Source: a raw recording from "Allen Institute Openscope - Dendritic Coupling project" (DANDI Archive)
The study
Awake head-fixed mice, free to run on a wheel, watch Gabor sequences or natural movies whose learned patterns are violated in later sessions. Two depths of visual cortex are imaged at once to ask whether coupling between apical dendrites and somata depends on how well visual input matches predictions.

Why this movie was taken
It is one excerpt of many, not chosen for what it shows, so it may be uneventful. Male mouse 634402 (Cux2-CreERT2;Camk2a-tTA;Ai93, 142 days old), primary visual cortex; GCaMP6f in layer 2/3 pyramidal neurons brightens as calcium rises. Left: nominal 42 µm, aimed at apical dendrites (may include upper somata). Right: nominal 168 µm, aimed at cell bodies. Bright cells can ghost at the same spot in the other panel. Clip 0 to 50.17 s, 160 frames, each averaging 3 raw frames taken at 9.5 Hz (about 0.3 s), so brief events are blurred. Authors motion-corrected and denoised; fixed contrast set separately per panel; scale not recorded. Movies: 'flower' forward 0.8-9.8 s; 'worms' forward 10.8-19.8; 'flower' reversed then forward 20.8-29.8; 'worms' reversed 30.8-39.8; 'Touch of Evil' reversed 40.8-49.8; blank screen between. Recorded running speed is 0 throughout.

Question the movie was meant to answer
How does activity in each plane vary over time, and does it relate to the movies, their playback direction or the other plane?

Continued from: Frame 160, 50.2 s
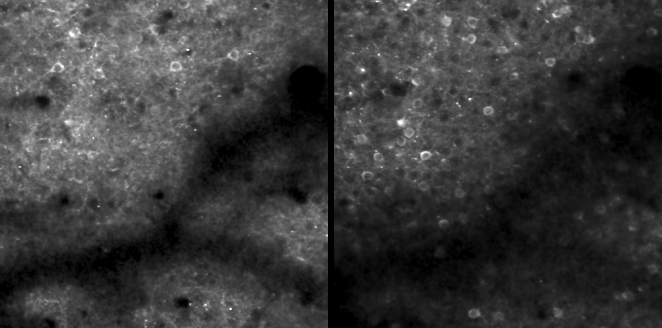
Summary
Layer 2/3 pyramidal neurons combine visual drive near the soma with contextual input to apical dendrites. Spikes and dendritic events admit calcium, which GCaMP6f reports with a lag; in this mouse line, population imaging misses most one-spike events (PMC8060029), so visible flares are probably mainly bursts. In this still mouse, activity was sparse and its active set kept changing.

During 'flower', a vessel-edge soma burst twice (0.9, 2.5 s) and small groups flared at 5.4-7.9 s. One deep neuron then burst strongly at 12.3, 14.8 and 18.0 s in 'worms', again at 18.9 s, in the blank at 20.5 s, and at 23.0 s in 'flower'. The largest group of deep somata was active at 19.2-19.6 s, late in 'worms'. A beaded arbor lit almost together at 21.1-21.5 s and mostly cleared within a second. The vessel-edge soma saturated again from 29.0 s. Reversed 'worms' was quietest.

In the shallow plane, thin processes flared, some repeatedly (11.0 and 24.9 s). An upper soma and its sideways process brightened together at 37.5 and 45.8 s. By 50.2 s most cells were near baseline.

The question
The movie answers this partly. Variation over time is clear: both planes show brief events in few cells. No onset, offset or direction brought a population-wide response, though a few cells rose together around the 39.8 s offset and just after 'Touch of Evil' began. Across 176 active sites, timing repeated across presentations no more often than chance. Each condition appears at most once, and 'Touch of Evil' only reversed, so direction cannot be tested.

Coupling between planes is suggested, not established. Shallow rings over deep somata are ghosts, at roughly a fifth to two-fifths of the deep signal. Two cases are not ghosts: a straight shallow process that peaked in the same frame as a laterally displaced deep cell at 6.0, 16.1 and 36.0 s, and the 21.5 s arbor, which has its own bright branches in each plane. Most other shallow flares have no traced soma.

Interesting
The straight shallow process and the deep edge cell fired together three times, but at 46.1 s the deep cell fired alone. This could be one neuron whose dendrite sometimes fails to follow, or two cells with shared input. All four events came 5.2-5.3 s into a presentation, in different movies, and none in the third. Confidence in the pairing is fairly high (correlation 0.78 at zero lag, above every time-shifted comparison). It is low for movie locking, which is borderline once all sites searched are counted. Tracing the process to its soma and repeating each movie many times would test both.

The arbor lit in both planes just after reversed 'flower' began, its branches converging on a round body that brightened with them and faded more slowly. It may be one neuron's dendritic tree, the body being its soma or trunk. I am sure of the synchrony and fairly sure that it spans both depths, but unsure of its identity. Sparse labelling with a stack between the planes would settle it.

The bursting neuron spaced its first three strong bursts about 2.8 s apart, but later peaks came at 0.9 to 2.5 s, so a rhythm is doubtful. Its firing across two movies and a blank points to ongoing drive, perhaps arousal or network state. Long blank-screen recordings with pupil tracking would test that.

